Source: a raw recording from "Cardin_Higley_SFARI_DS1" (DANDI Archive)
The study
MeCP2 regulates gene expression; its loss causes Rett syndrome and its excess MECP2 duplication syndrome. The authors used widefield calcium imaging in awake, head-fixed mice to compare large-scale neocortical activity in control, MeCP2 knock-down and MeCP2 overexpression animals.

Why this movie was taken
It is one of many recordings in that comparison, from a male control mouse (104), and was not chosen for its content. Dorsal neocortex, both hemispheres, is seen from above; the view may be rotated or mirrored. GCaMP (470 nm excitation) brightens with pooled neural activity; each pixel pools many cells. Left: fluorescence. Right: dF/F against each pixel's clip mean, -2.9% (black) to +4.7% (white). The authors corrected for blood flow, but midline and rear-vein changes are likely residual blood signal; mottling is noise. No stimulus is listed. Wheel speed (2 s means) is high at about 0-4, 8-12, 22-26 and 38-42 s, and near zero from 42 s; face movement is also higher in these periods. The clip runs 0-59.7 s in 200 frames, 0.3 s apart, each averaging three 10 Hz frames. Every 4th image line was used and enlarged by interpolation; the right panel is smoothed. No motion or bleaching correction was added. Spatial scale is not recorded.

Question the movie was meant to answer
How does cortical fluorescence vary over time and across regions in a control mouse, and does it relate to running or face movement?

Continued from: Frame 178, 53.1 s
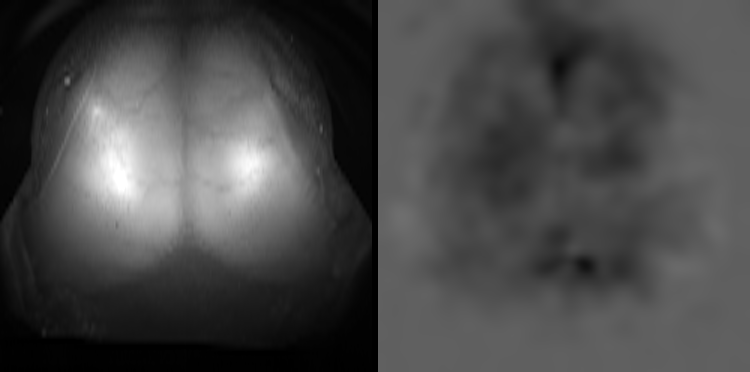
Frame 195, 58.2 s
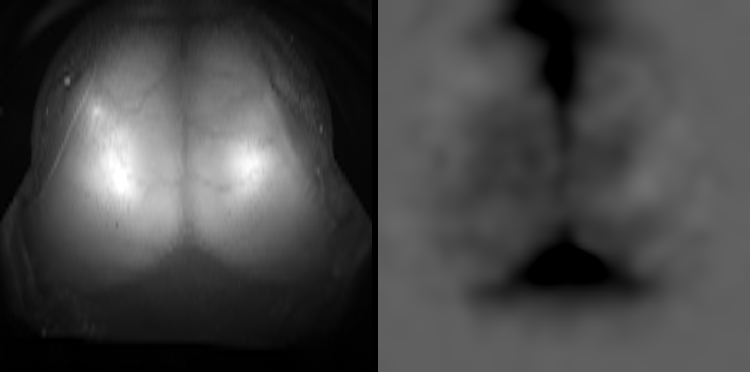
The cortex stays in its quiet state apart from one more short, broad pulse, then sags slowly. At 53.7 s central, posterior and lateral areas on both sides stand about 0.5–1% above their clip mean, a rise of more than 1% in 0.6 s. A frame later most have fallen below it, but an anterolateral patch in one hemisphere holds about 1% without a clear counterpart until it too fades by 54.3 s. It could be face or forelimb sensorimotor cortex handling a small one-sided movement, though no such movement is resolved here. Here the local activity outlasts a broad pulse, whereas at 50.4 s a local patch came before one, so local activity is not always the starter.

After a dip at 54.6 s cortex returns to within 1% of its mean at 54.9 s, then sinks, with central, posterior and frontal areas about 1–1.5% low by 57.3 s. By 58.2 s anterolateral cortex and one posterolateral patch are back near their means, while the paired possible limb areas remain about 1% low, as in earlier pauses. Weak limb drive would fit.

The rear sinus is still below its mean during the 53.7 s pulse, so it does not readily explain that rise. The sinuses lie beyond −2.9% from 54.0 s on and may deepen the sag, most of all in medial frontal cortex beside the midline.

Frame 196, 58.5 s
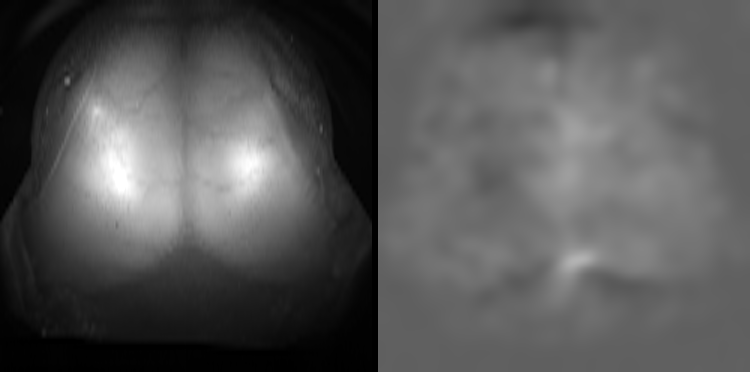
The cortex switches from its quiet low into a modest, broad active state within 0.3 s, again without a running bout. Most of both hemispheres moves from up to about 1% below its clip mean to roughly 0.5–1% above, with medial cortex, probably including retrosplenial areas, highest near the midline. Such a sudden shared gain would fit a brief arousal or thalamic pulse, perhaps with a postural or face movement, though neither is resolved here. It resembles the abrupt rises at 33.6, 47.7 and 53.7 s, so brief broad activation recurs in this mouse while the wheel is nearly still.

The possible limb sensorimotor areas rise with the rest but do not lead, one reaching about 0.3% and its partner almost 1%, consistent with little limb drive.

The rear sinus jumps from below −2.9% to about 2%, with a bright spot beside a darker band, as at 22.2 s. The brain surface does not measurably shift sideways, so blood signal is the likelier contaminant. The medial excess is least secure, whereas the lateral gains are harder to attribute to the sinuses.

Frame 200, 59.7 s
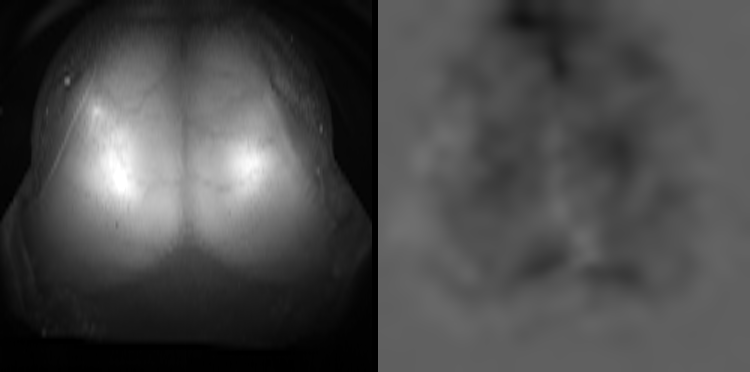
The cortex loses its brief activation almost at once and ends the clip in its quiet state. By 58.8 s most areas have fallen back to about their clip mean. The paired, possibly limb sensorimotor areas lie almost 1% below theirs by 59.1 s, and a low of roughly 1% follows in central and posterior cortex at 59.4 s. At 59.7 s medial posterior cortex has partly recovered and one lateral patch is slightly above its mean, while the pair stays lowest, unequally, as expected with little limb drive.

The 58.5 s rise was a one-frame peak that faded along with the rear-sinus bright spot. It could be a short neural pulse, as with a twitch, a rapid blood-related change, or both. The slower 51.3 s episode, whose local start preceded the sinus surge, is the better evidence for broad activation without running. The sinuses are about 2% low at 59.4 s and may deepen that low.

Across the clip, four runs coincide with bilateral activation, and the pair makes the largest swings between running and stillness, but one control recording cannot establish cause or any MeCP2 effect.

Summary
The dorsal cortex of this awake control mouse alternates between broad bilateral activation and quiet lows. Spiking and synaptic input bring calcium into neurons and brighten GCaMP; thalamic, callosal and neuromodulatory inputs probably make distant areas change together. Activity was raised during the first run (0–4 s), rebounded briefly at 5.7 s, then fell to a deep low by 7.8 s. Abrupt bilateral rises, led by posterior, probably visual, cortex, followed near the next three run onsets (8.4, 22.2 and 37.5 s). The third run gave the strongest surge (22.5 s), which gave way to paired central-anterior areas, perhaps limb sensorimotor cortex. These peaked at 23.4 s and almost as high at 41.4 s. Late in every run they rose or held while neighbouring cortex fell, then became among its lowest areas. Lows between and after runs were broken by short broad pulses without running (15.6, 31.2, 33.6, 47.7, 53.7 and 58.5 s) and a longer one at 51.0–51.6 s.

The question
The movie answers this partly. Cortical fluorescence varies mostly together across both hemispheres, by a few percent, with regional differences in timing and size. All four runs coincide with broad activation, and lows dominate the pauses (7.8, 13.2, 16.8, 29.1–30.6 and 44.7 s). In 2 s averages, regional signals correlate with wheel speed (about 0.8–0.9) and face movement (about 0.8–0.9), but these two correlate at 0.92 with each other, so this clip cannot separate them. Among nearly still periods the relation to face movement is weak and not established. The link to running is imperfect: broad pulses occur without it. Two-second averages cannot show which leads. No sideways brain shift large enough to explain the steps was measurable. Blood signal remains a concern: the sinuses rise and fall with the cortex, and in other mice haemoglobin in large draining veins drops early after locomotion starts (PMC11931294).

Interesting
First, the paired central-anterior areas rise or hold near the end of all four runs while neighbours decline (4.2, 11.7, 25.5–26.4 and 40.5–42.3 s), but fall early after activations without clear running (6.0–6.6 and 52.8 s). They may process final steps, braking or posture. In other mice walking spontaneously, somatosensory areas are the most activated during steady walking (PMC10120783). I am fairly confident of the pattern, less of their identity. Paw tracking with limb-touch mapping could test this; calcium-independent 405 nm or reflectance imaging would check for blood signal.

Second, activation tends to begin faster than it ends and passes from posterior to central-anterior cortex. Posterior areas led at 8.4, 22.2 and 37.5 s and the pair overtook them later in each run, fastest in the third (by 22.8 s). Voltage imaging elsewhere found arousal depolarizes, then hyperpolarizes, primary visual cortex (PMC5883328), which might make its lead brief. Confidence is moderate. Aligning many bouts to fast wheel and pupil traces, with acetylcholine sensor imaging, could test it.

Third, short broad pulses recur without running. One grew from a one-sided lateral patch (50.4–51.3 s), while at 54.0 s a one-sided anterolateral patch outlasted a pulse instead. Twitches or brief arousal could produce them, with blood signal adding to those in which the sinuses flash (33.6, 47.7 and 58.5 s). Confidence is moderate that they occur, low about cause; fast whisker and body video with a calcium-independent channel could test this.

